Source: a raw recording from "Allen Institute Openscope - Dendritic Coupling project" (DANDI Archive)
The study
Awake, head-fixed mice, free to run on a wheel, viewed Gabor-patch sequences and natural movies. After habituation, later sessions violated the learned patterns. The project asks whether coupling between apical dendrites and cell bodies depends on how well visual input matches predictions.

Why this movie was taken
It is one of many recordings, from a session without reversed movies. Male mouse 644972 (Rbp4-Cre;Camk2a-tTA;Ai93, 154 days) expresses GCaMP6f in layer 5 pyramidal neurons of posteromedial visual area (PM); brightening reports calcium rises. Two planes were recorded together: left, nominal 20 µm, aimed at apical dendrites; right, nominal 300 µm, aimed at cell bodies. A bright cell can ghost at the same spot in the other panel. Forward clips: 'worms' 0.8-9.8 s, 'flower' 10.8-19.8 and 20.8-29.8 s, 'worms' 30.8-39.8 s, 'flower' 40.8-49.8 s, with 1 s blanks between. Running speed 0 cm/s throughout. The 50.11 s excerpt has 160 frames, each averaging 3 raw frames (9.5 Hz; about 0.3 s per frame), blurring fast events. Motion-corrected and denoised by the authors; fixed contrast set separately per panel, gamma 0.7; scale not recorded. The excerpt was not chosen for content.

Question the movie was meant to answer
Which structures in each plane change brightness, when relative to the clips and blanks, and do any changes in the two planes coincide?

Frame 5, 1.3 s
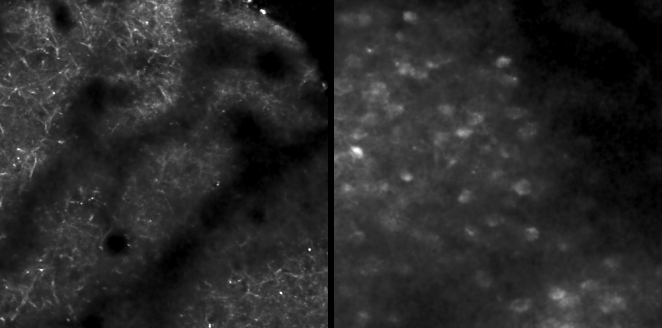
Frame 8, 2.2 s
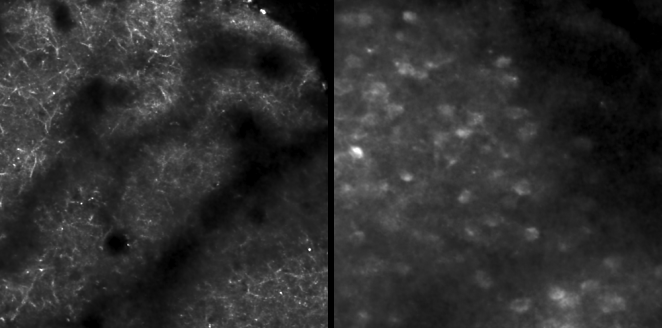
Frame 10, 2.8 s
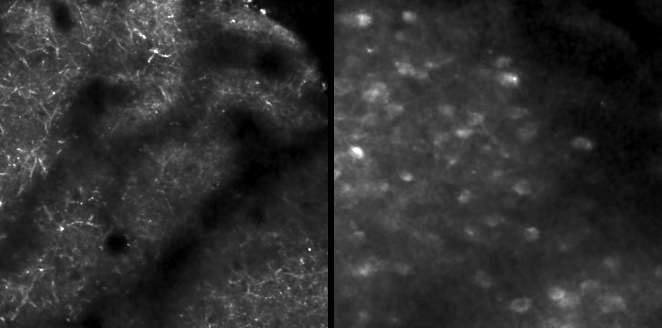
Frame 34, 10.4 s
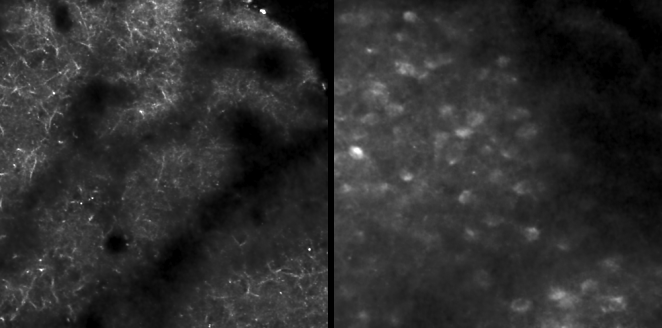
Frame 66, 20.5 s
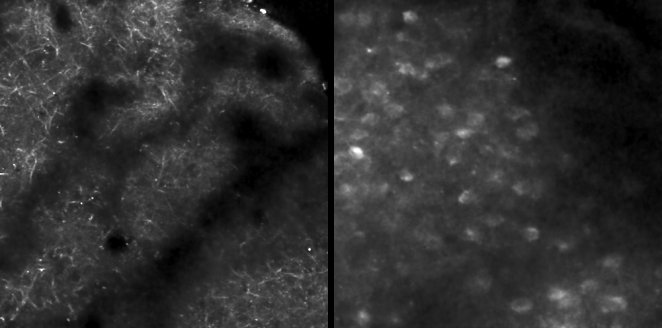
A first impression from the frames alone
An unlisted repeating group: trunk-like point, edge tuft branches and an out-of-focus haze flare together at about 4 s and 21.4 s. Seen: at 4.1 s and 21.4 s the same deep point is sharply bright, a diffuse patch lower in the deep plane is brighter, and short tuft branches at the same field edge flare. The point is dim in most other sampled frames. Inference: the point is an apical trunk cut across, and the haze may be the soma or basal dendrites of the same neuron out of focus. The notes treat 21.4 s as one soma with its tuft, but the soma that saturates at 21.4 s is quiet at 4.1 s, so some of those branches probably belong to this other neuron. The group also spans two clips ('worms' and 'flower').

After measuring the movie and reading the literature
A blurred deep patch flares with surface branches
In one mouse, a blurred patch in the deep image brightened together with one short branch near the brain surface in three of three recordings over six days, most simply because both belong to one nerve cell, while a sharp deep dot that flared with them may be a leak of the surface image.

Two limits come first. No z-stack exists, so it is untested that the parts form one cell, and the superficial branch is clipped, so a ghost cannot be tested by proportion.

The reader saw a real group. A sharp deep point, a hazy deep patch and short superficial branches flare together at frames 13-15 and 68-71, with a weaker third event at 112-113. The soma that saturates at 21.4 s is silent in the first and third events, so separating it from these branches was right.

The firm part is haze and branch. With positions fixed in the main movie and carried to two later sessions of the same mouse by registering each panel alone, they correlate at 0.84, 0.84 and 0.74: three of three sessions over six days, under natural movies and Gabor sequences. None of 76 other deep sites and none of 113 other superficial branches did so. The coupling is not all-or-none. Haze passed 5 MAD in 7 of 11 branch events, was 3.9-4.9 in three and 2.1 in one; one of eight haze events lacked the branch. The simplest reading is one layer 5 neuron whose soma or proximal dendrites lie out of focus (about 80%). Two neurons that habitually fire together remain possible.

The point is less secure. It lies within a pixel of a superficial dot bright at rest. One day later, with the two planes' tissue displaced 5-6 px relative to each other, the deep plane at frames 64-66 shows a copy of the elongated superficial branch at the superficial position. That favours crosstalk, of which the record warns. But only three of six later branch events leave a mark at the superficial position, and at one of them (frame 95) the mark lies at the deep-tissue position. In the main movie, part of the branch lights at frames 108-109 without the point, and the point outlasts it at frame 71. Bright resting dots leave no ghost, and day 160 shows almost no leak. I put a ghost at 65% and a true trunk at 20%.

Could processing have made this? Averaging three frames hides order and can merge events within 0.3 s, and denoising may stretch decays, but neither links one distant pair selectively across three sessions. The excerpt was not chosen for content, yet 50 s per session gives few events and no basis for a clip preference. Crosstalk could have made the point; it is unlikely to have made the haze, about 100 px from the branch.

Joint soma and tuft transients are known in V1 layer 5 (PMC6974354). Left as new are one re-found pair in PM and a caution about calling deep points trunks.

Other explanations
Two different co-active neurons, about 15%. For: no z-stack; few events (11). Against: other strong deep partners in the main movie do not persist, e.g. the saturated soma gives r 0.56, -0.24, 0.03, whereas this pair persists under natural movies and Gabors.
Haze from ghosting, scattered light, global brightness or z-motion, about 5%. Against: about 100 px from the branch, background subtracted, 0 of 76 control sites share it.
For the point: a real vertical trunk of the same neuron, about 20%. For: dissociations at frames 71 and 108-109 and the frame 95 mark. Against: must overlap the superficial dot within 1 px across a nominal 280 um; spot at the deep-tissue position in only 1 of 6 later branch events. Unrelated deep process or undecided, about 15%.
These branches as tuft of the soma saturated at 21.4 s: not favoured, since that soma is silent at frames 14 and 112 and does not follow the branch on the other days. Other branches lit only at 21.4 s may still be its tuft.

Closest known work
Nearest, opened in passages: PMC6974354, layer 5 neurons of V1 with soma, trunk and tuft imaged semi-simultaneously. Almost all tuft events were also visible in the soma and about 40% of somatic events faded before the tuft. Same: soma and tuft flare together. Differs: identified neurons there; here one inferred pair in PM, with the haze out of focus, re-found in three sessions. What is left as new is only that re-finding, plus the ghost caution.
PMC10860604 (opened in passages and Methods): same driver line, somata and dendrites in different cells.
PMC13537764 (opened in passages): longitudinal imaging of tufts and somata in frontal cortex; the passages read report populations, not matched pairs.
Seen only in search results: PMC7001879, PMC11677229, PMC10192216, PMC8599518, PMC11640578. The mesoscope paper by Orlova, cited in PMC10860604, was not found.

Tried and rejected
Clipped-pixel count against point height: Pearson 0.81 in the main movie and 0.71 on day 155, but rank correlation in the main movie only 0.07, so not decisive. Ghost measured on branch pixels beside the point in the main movie: none, slightly negative. Pixelwise cross-panel correlation at zero offset is weak (0.029 in time, 0.18 static). Same-pixel leak on day 160 fell to 0.2-0.3% and to about zero at clipped pixels. Day 155 leak estimates at small changes (4%) may include shared activity. First registration failed on a library option; redone by template matching. Branch positions in a check had been adjusted to nearby dots; repeated with strict positions in a check. Order of haze and branch cannot be resolved at 0.3 s per frame.

